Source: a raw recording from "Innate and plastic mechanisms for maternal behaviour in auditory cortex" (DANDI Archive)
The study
The authors image calcium in excitatory or inhibitory neurons of the auditory cortex of female mice while playing tones, recorded pup distress calls, or calls morphed in tempo. They ask how much of the cortex's sensitivity to pup calls is innate, and how experience with pups and oxytocin shape it.

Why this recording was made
It is one of many across animals, cell types and sound sets, not selected for its content, and may be uneventful. Mouse EV31 (C57BL/6) is a virgin female co-housed with a mother and litter. The single grey panel shows in vivo two-photon imaging of the left auditory cortex, with a calcium indicator (type not recorded) in inhibitory neurons; a cell brightens as calcium rises with firing. Pup calls were played; the session label appears to list calls j1a, j8a and j3a, but sound times are not stored, so no change can be tied to a call. The clip is an excerpt (raw frames 878-1111 of 1220) lasting 58.62 s, about 0.26 s per frame. A 5-frame running mean (1.3 s) and slight smoothing blur fast events. Contrast is fixed. Motion and bleaching are uncorrected, so shifts or focus drift may alter brightness. Fine flicker is photon noise. Scale is not recorded and orientation is uncertain.

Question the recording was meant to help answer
How do inhibitory neurons in the auditory cortex of a pup-experienced virgin respond, if at all, to different pup calls?

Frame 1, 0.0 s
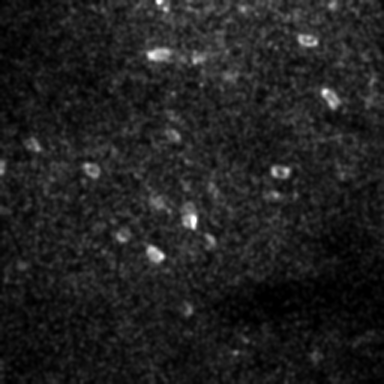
Inhibitory neurons of the auditory cortex are the only cells labelled here, so roughly a dozen and a half scattered somata stand out while the far more numerous excitatory cells around them stay dark. Interneurons release GABA onto excitatory cells and onto one another, setting how strongly and how precisely in time the cortex answers sound. When they fire, calcium enters through voltage-gated channels and the indicator brightens, decaying more slowly than the spikes themselves. In earlier work, virgins with retrieval experience had excitation and inhibition better balanced in this cortex than naive virgins, with oxytocin helping (PMC4649022); this recording asks whether such cells respond to different calls.

At this moment the population is unevenly lit. Several somata are rings with dark centres, as expected when the indicator is kept out of the nucleus; a ring shows where the indicator sits, not whether the cell is firing. A few look brighter, including an upper soma, the elongated cell, the lower cell of a touching pair near the centre and another close by. These could be firing, but could equally express more indicator or sit better in focus, so a single frame cannot decide. The faint haze between somata probably includes the interneurons' fine dendrites and axons. The dark zone free of cells is probably the shadow of an overlying blood vessel.

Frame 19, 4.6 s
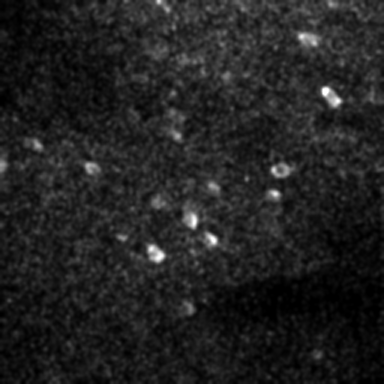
The optical section most likely shifted to a slightly different depth in the cortex around 2 s, so this interval shows less about inhibitory firing than the brightness changes suggest. The brightest upper interneuron and its fainter neighbour fade to near background, mostly between 1.5 and 3.5 s. Over about the same period, the small soma beside the central pair and the one below the large ring-shaped cell brighten and stay bright, and the elongated cell dips and recovers.

Calcium clearing from one group while another fires could produce such opposite changes, and interneurons do inhibit each other. But the whole field steps slightly sideways at about 2 s, and somata change outline: two former rings now look filled, and another shrinks to a small cap. That fits a section leaving the level of the nucleus as the brain moved. The large ring keeps its dark nucleus and similar brightness, so the shift is small or uneven. Some real activity may be mixed in, but no call response can be claimed.

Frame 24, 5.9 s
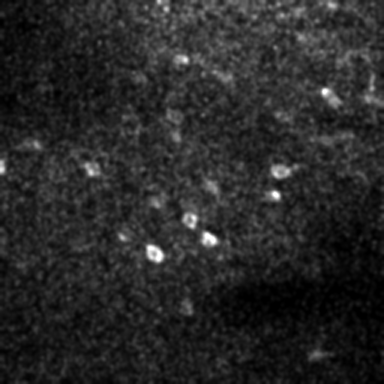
Much of the labelled network brightens together here, the first sign of a shared calcium rise among the inhibitory neurons. The haze between somata, where their neurites lie, gains nearly a quarter in brightness between about 5.1 and 5.9 s. In other cortex such haze reports pooled activity of many axons and dendrites (PMC5519560). An upper soma emerges at the same time, and the small soma below the large ring-shaped cell, the one below the central pair and the brightest cell all reach higher levels than at 4.6 s. Thin processes near one edge and beside the soma beyond the vessel shadow also appear, as calcium entering dendrites could cause.

Movement still contributes. The field slips slightly sideways during the rise, the central soma and its lower neighbour regain dark nuclear centres, and the large ring-shaped cell's nucleus partly fills as a short process, probably a proximal dendrite, emerges. Two upper cells also dim, the one near the elongated cell strongly. A small depth change could explain these outlines, but less easily a haze that brightens in every part of the field. Whether sound, arousal or movement drove the rise cannot be told.

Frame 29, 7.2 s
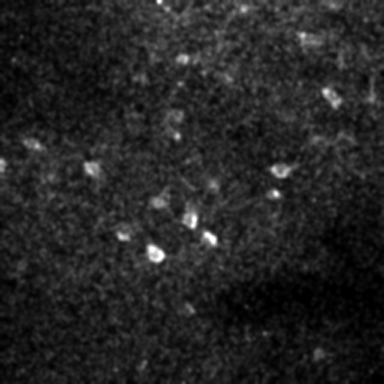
The shared rise crests and begins to subside, as calcium clearing after a brief period of population firing would produce. The haze peaks at about 6.1 s, more than a quarter above its level a second earlier, and has lost about two thirds of that gain by 7.2 s. The upper soma that emerged with it peaks near 6.4 s and then dims, as does the small soma below the large ring-shaped cell. The small soma beside the brightest cell lags slightly, peaking near 6.7 s, which fits calcium building up in a soma over several spikes. These falls are slower than spikes would be, but the 1.3 s averaging also stretches them.

The section has not been still either. The elongated cell loses its bright tip while its body resolves into a rim, the large ring-shaped cell regains a clear nucleus as its proximal process fades, and the small soma's signal sits on one side as a crescent. Depth change therefore shapes individual cells, while the common rise and fall of the haze and several somata favours shared activity. Its link to a call is unknown.

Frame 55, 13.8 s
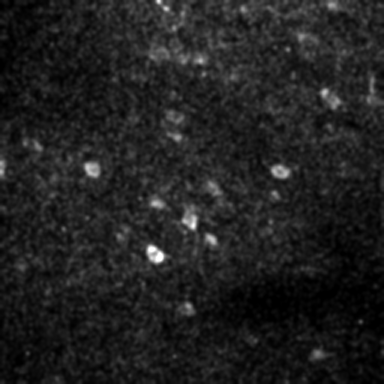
The network brightens twice more, near 9.2 and 11.8 s, while movement continues to redraw single cells. Each time the haze rises by roughly a tenth or more within about a second and then falls. With the second rise, the ring-shaped soma furthest from the vessel shadow, the elongated cell and the central pair's upper partner brighten. The soma on the opposite flank of the pair follows, climbing from about 11.3 s to a peak at 12.8 s and fading by 14 s, a time course that fits a calcium transient.

The small soma beside the brightest cell, high at 7 s, partly recovers with the 9.2 s rise and is faint by 11.5 s; the small soma below the large ring-shaped cell dims over much the same period. Calcium clearance would do this, though loss of focus could too. The soma below the pair drops at 9.5 s, recovers by 10.5 s and drops again, while the pair's lower cell dims and recovers around the same times and the field drifts sideways, which favours movement there. So shared activity and movement are mixed, and no sound can be assigned.

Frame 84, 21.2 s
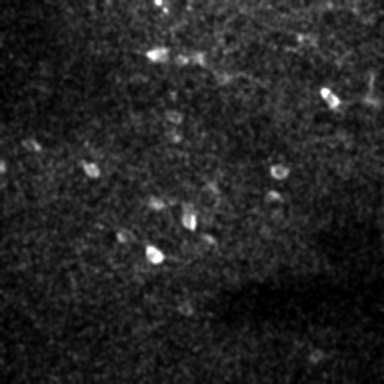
Several upper interneurons brighten together, joined by the haze around them, which favours shared drive more than a section change alone. After a quiet stretch near 16 s, the soma at the row's far end climbs to a plateau by about 18 s, the row's end soma rises to a peak near 20 s, and the middle member appears from about 19 s. The elongated cell, dimmest near 16 s, climbs to 19 s, dips, and climbs again at 21 s. The haze rises by about a tenth at 19.2 s, falls a little, and rises again from 20.5 s. Two closely spaced steps suggest two bouts of activity, and the sustained somatic signals suggest prolonged firing or incomplete calcium clearance between them.

The field moves little sideways after about 17 s. Even so, the far soma gains a tapered end and the elongated cell regains its bright tip, as a slow change of depth would also produce. The two somata nearest the vessel shadow fade late in the interval, which a tilt could explain. The small soma beside the brightest cell returns by 21.2 s with the second rise. A link to a call is possible but cannot be shown.

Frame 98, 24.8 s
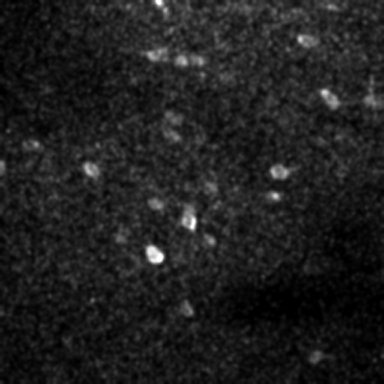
The interneurons show one of the clearest shared rises of the recording so far, cresting around 22 to 23 s and then clearing. The haze peaks first, near 21.8 s. The small soma beside the brightest cell peaks close to it, the row's middle soma and the elongated cell near 22.5 s, and the pair's upper partner, the small soma below the large ring-shaped cell and the brightest cell near 23 s. The pair's upper partner and the small soma roughly double or more. Haze leading somata by up to a second fits synaptic input and neurite activity followed by calcium build-up in cell bodies. Most then decline over one to two seconds, as calcium clearance would produce.

Movement explains this less well than before. The field is nearly still, the small soma brightens with its outline largely unchanged, and somata in different parts of the field rise together. Some depth change remains likely: the tapered far soma becomes less filled as it fades, the soma above the elongated cell sharpens into a ring, and the large ring shows its side process again. The event comes about 10 s after the rise at 11.8 s, but sound times are needed to tell whether a call evoked it.

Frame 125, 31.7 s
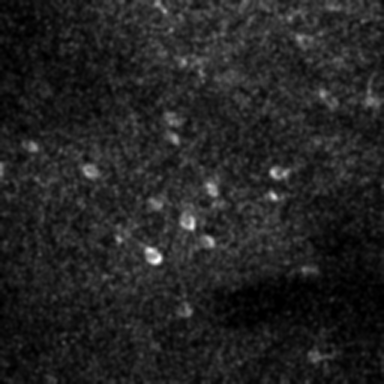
The shared activity dies away, and the section then meets the cells at another depth around 30 s. The row of upper somata dims first and is almost gone by 28.2 s, a decline that began at the 22 s crest and could be calcium clearance. The elongated cell and the ring above it brighten again until about 27.6 s, then fade. A weak rise in the haze near 28.7 s is accompanied by the ring-shaped soma furthest from the vessel shadow and the brightest cell.

At about 30 s movement is the better explanation: the field slips slightly sideways while the central pair, the soma on its flank and the brightest cell all dim together, and the soma below the pair swells into a crescent by 30.7 s. The brightest cell regains its dark nucleus and shows a thin process, probably a dendrite. From about 31.2 s the haze begins to brighten again, and by 31.7 s the small soma beside the brightest cell, the one below the large ring and the soma beyond the vessel shadow, with its own process, all reappear. That return looks like the start of another shared rise.

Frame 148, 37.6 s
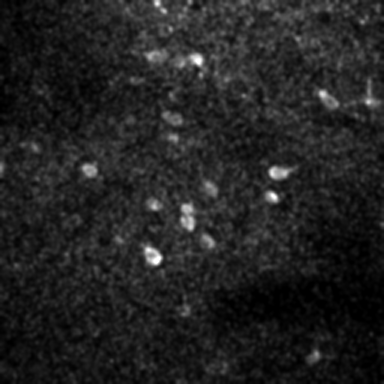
A brief, network-wide calcium rise is the main event here, cresting near 32.3 s. The haze climbs by about a fifth from its low at 30.7 s, most strongly on both sides of the vessel shadow, where it gains some 40 to 50 per cent. The small soma beside the brightest cell goes from near background to bright within about a second and is faint again by 34.8 s. The small soma below the large ring-shaped cell more than doubles, peaking at 32.8 s and falling over two seconds. The soma beyond the vessel shadow and its process brighten and fade with them, as does a thin process at the margin of the vessel shadow. Fast rise, slower somatic fall and a nearly still field favour firing.

As these cells fade, the row's end soma rises abruptly between about 33.8 and 34.8 s and stays bright, so activity or depth now favours a different cell. From about 36 s the pair's upper partner, the large ring-shaped cell and the small soma below it brighten too, with the haze. The large ring's nucleus fills as it does so, which depth could explain. The 32.3 s rise follows the 21.8 s one by about 10 s, suggesting a regular trigger such as sound.

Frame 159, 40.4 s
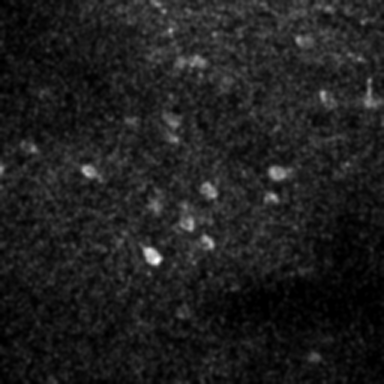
Several interneurons reach another peak at about 38 s and then dim over the next two seconds, a sequence that fits shared activity followed by calcium clearance. The central pair's upper partner is at its brightest so far near 38.1 s and falls steadily. The row's end soma stays high until about 38.5 s before fading, its middle neighbour peaks near 38.4 s, and the small soma below the large ring-shaped cell fades over the same period. The haze rises only weakly, mainly around the upper cells, so fewer neurites seem to be involved than at 32.3 s. The elongated cell peaks later, near 39.2 s, so not all cells share one time course.

From about 39.4 s the change quickens and movement joins in: the field slips slightly sideways at 40.4 s, the pair's lower cell dims sharply, the elongated cell shrinks to a tip and faint rim, and the small soma becomes a cap. Meanwhile the soma above and beside the pair becomes compact and the brightest cell's nucleus fills in. The gradual fall before 39.4 s therefore looks more like clearance, and the abrupt changes after it more like a new depth.

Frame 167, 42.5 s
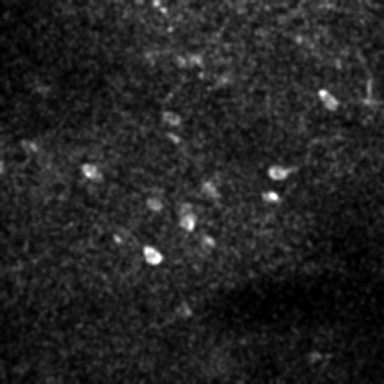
The tissue first settles back from its brief slip, and then a shared calcium rise begins. By about 41 s the field has returned sideways, the pair's lower cell has recovered and the brightest cell's nucleus clears, while the soma above and beside the pair loses its compact outline. From about 41.7 s the haze brightens by roughly a tenth, and the small soma below the large ring-shaped cell doubles by 42.5 s. The elongated cell rises over the same second, and the ring-shaped soma furthest from the vessel shadow and the small soma beside the brightest cell rise with them.

The large ring-shaped cell also brightens and its side process lengthens, as calcium entering a dendrite could cause, though depth could too. The upper row stays faint, so the rise is selective or the section misses those cells. Because the field had already resettled, the second step is better explained by shared excitatory drive than by movement. It comes about 10 s after the 32.3 s rise, as that one followed the 21.8 s rise, a spacing that suggests repeated sounds; but no sound times are stored to confirm it.

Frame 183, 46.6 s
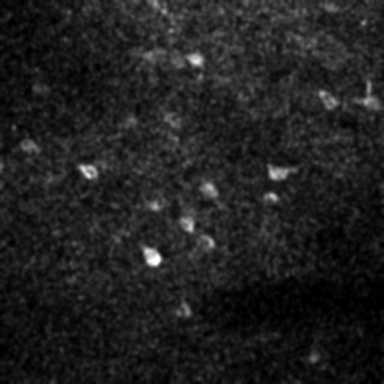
The shared rise crests just after 42.5 s and then clears at different rates in different interneurons. The haze peaks near 42.7 s and is back to its earlier level by about 44 s. The elongated cell falls steeply between 43 and 44 s. The small soma below the large ring-shaped cell peaks near 43.0 s, holds much of its signal until about 45.6 s with a small second rise, and then returns to a dim cap of the same outline, as clearing calcium would leave it. The row's end soma brightens by 43.5 s and stays bright, outlasting the haze, so it is either still firing or sitting better in the section than before. Its far row-mate rises from 43.5 s and fades by 46.6 s.

A weaker rise in the haze near 45.6 s includes the brightest cell and the ring-shaped soma furthest from the vessel shadow. Towards the end movement returns: the field slips slightly sideways, the large ring-shaped cell becomes angular and loses its clear nucleus, and the pair's upper partner almost vanishes while the soma above and beside it becomes a filled body. These last changes favour a new depth.

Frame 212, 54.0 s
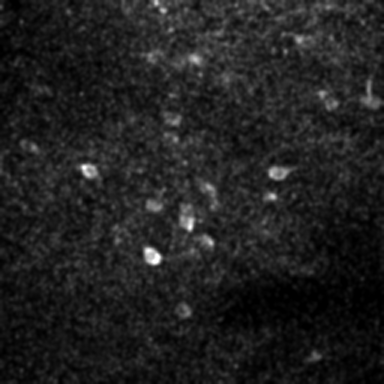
Movement accounts for the first part of this interval and a shared calcium rise for the most striking later part. Around 47 to 48 s the field is displaced slightly, the pair's upper partner vanishes, the pair's lower cell dims and the row's end soma falls steeply. The end soma recovers at 49.1 s, fades again by 50.2 s and returns from about 51.7 s, while the soma above and beside the pair peaks near 48.6 s and then thins. Repeated bursts could do this, but changes in outline nearby, including the elongated cell splitting into a tip and rim, make depth as likely.

Near 52.2 s the haze rises by about a tenth and the pair's upper partner more than doubles within a second. The row's end soma, the small soma below the large ring-shaped cell, the faint soma beside the brightest cell and the one beyond the vessel shadow brighten within the next second, and most fade by 54.0 s. The field is steady then, so shared excitatory drive is the better explanation. This rise falls about 10 s after the one at 42.7 s, extending the regular spacing. Sound is a plausible trigger, but remains unproven.

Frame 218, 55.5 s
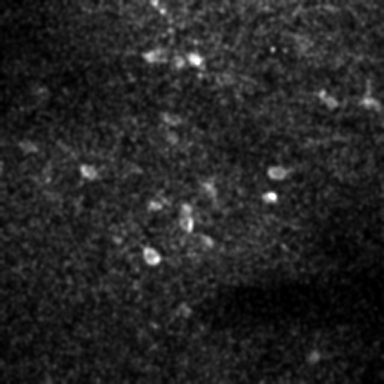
The interneurons brighten together again only about three seconds after the 52.2 s rise, with a partly overlapping set of cells. The haze climbs by about a tenth from 54.5 s. The small soma below the large ring-shaped cell nearly doubles from 54.3 s and is among the brightest cells by 55.5 s, the row's end soma reaches its highest level so far, and the pair's upper partner recovers. The row's far soma doubles by 55.5 s and its middle member emerges. Recruitment of the same cells twice fits shared excitatory drive, and the short interval shows that such rises do not all keep to the 10 s spacing; some may be spontaneous or linked to arousal. The 1.3 s averaging could hide sharper onsets.

Other cells go the opposite way. The ring-shaped soma furthest from the vessel shadow loses about a third of its signal, and the large ring-shaped cell dims as its side process shortens and its nucleus partly fills. Inhibition between interneurons could lower some cells while others fire, but the altered nuclear outlines point to a slight depth change as well.

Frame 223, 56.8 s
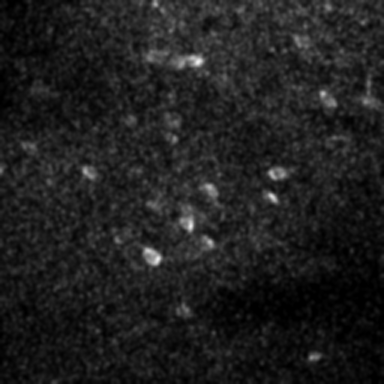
The shared rise subsides over about a second, as calcium clearance would produce, with a small movement near the end. The haze falls back to baseline by 56.8 s. The small soma below the large ring-shaped cell loses over a third of its signal; it looks like a slanted sliver because its rim drops out of view, but the shape of its signal is otherwise nearly unchanged, so clearance in place explains it well. The pair's upper partner halves. The row's end soma stays high until about 56.3 s and then dims, and its middle neighbour peaks only around then, so cells leave the shared event at different times.

The field also slips slightly sideways by 56.3 s. The large ring-shaped cell regains its dark nucleus as its side process fades, the soma above and beside the pair becomes a fuller crescent, and the ring-shaped soma furthest from the vessel shadow reaches its lowest level of this interval without any matching rise before. Those changes favour a new depth. The soma beyond the vessel shadow brightens as the haze peaks and stays up to the end, perhaps from slower clearance.

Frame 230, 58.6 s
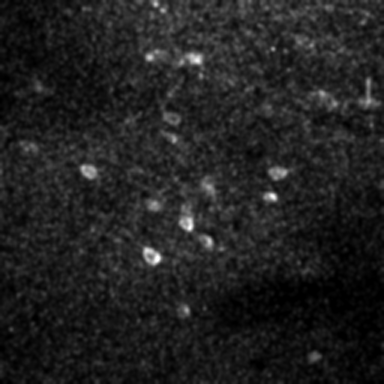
The network stays near baseline while a few interneurons brighten, so this last interval shows selective activity or a small change of depth rather than another network-wide rise. The small soma below the large ring-shaped cell climbs by about a third and becomes a compact bright body by 57.9 s, its third rise in about six seconds. Its outline is preserved as it does so, which favours renewed calcium entry. The haze rises only slightly, so few other cells appear to join.

Elsewhere, the field moves back slightly sideways by about 57.3 s, and the ring-shaped soma furthest from the vessel shadow and the pair's lower cell recover with it, which favours return to an earlier depth. Between the upper row and the central group a faint soma resolves into a ring by about 57.9 s, and a thin process, probably a dendrite, becomes traceable from it toward the row. Calcium could brighten a dendrite, but the simultaneous sharpening of the soma favours movement. The elongated cell fades and breaks up while the brightest cell's nucleus clears. No sound can be assigned to these changes.

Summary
Inhibitory neurons of the auditory cortex release GABA onto excitatory cells and one another, shaping how strongly and precisely the cortex answers sound. Their firing admits calcium, which brightens the indicator. Here their somata and the haze of neurites between them brighten together repeatedly. The haze peaks near 6.1, 9.2, 11.8, 19.2, 21.8, 32.3, 42.7, 52.2 and 55.5 s, by about a tenth to a quarter. The clearest somatic company comes at 22 to 23 s and 32 to 33 s, when the small soma below the large ring-shaped cell more than doubles. In other cortex, such haze reports pooled activity of many axons and dendrites (PMC5519560).

Movement is mixed in. The field steps sideways near 2 s, wanders until about 15 s, then drifts slowly, with small slips near 30, 40, 47 and 56.5 s when cells dim or change outline. At the peaks of 21.8, 32.3, 42.7 and 52.2 s it is nearly still.

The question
The movie gives a probable but unproven answer. From 11.8 s, five rises fall about 10 s apart (11.8, 21.8, 32.3, 42.7, 52.2 s), as repeated sounds could produce. The haze recurs at a similar interval in another recording of this mouse with pitch-shifted calls and in one of another experienced virgin, but not in two further recordings. Here the regularity is clearer after 14 s than over the whole clip, and the rises at 6.1, 9.2, 19.2 and 55.5 s do not fit it. If calls are the trigger, the small somata below the large ring and beside the brightest cell respond most regularly, but not every time: both are weak at 11.8 and 52.2 s. Without sound times, calls j1a, j8a and j3a cannot be compared, and one animal cannot isolate the effect of pup experience.

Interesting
1. Different cells join different rises: the 32.3 s rise is strongest around the vessel shadow, whereas the weaker one near 38 s favours upper cells and the central pair. Different calls might recruit different interneurons, or the section might sample them unevenly; confidence is low. Sound-aligned volumetric imaging with a calcium-insensitive second label would test this.

2. The central pair appears to touch, yet its upper partner brightens strongly near 23, 38 and 52 s while the lower changes much less. Neighbouring cortical interneurons can be electrically coupled (PMC5511827), so their mismatch could mean weak coupling, different inputs or different depths. Paired recordings and subtype staining would test it.

3. Sounds can evoke whisking and small body twitches in mice (PMC13326863). A call could therefore move the tissue and change firing together, and arousal might explain the off-beat rises. Video of face, body and pupil, with depth tracking, would separate these.

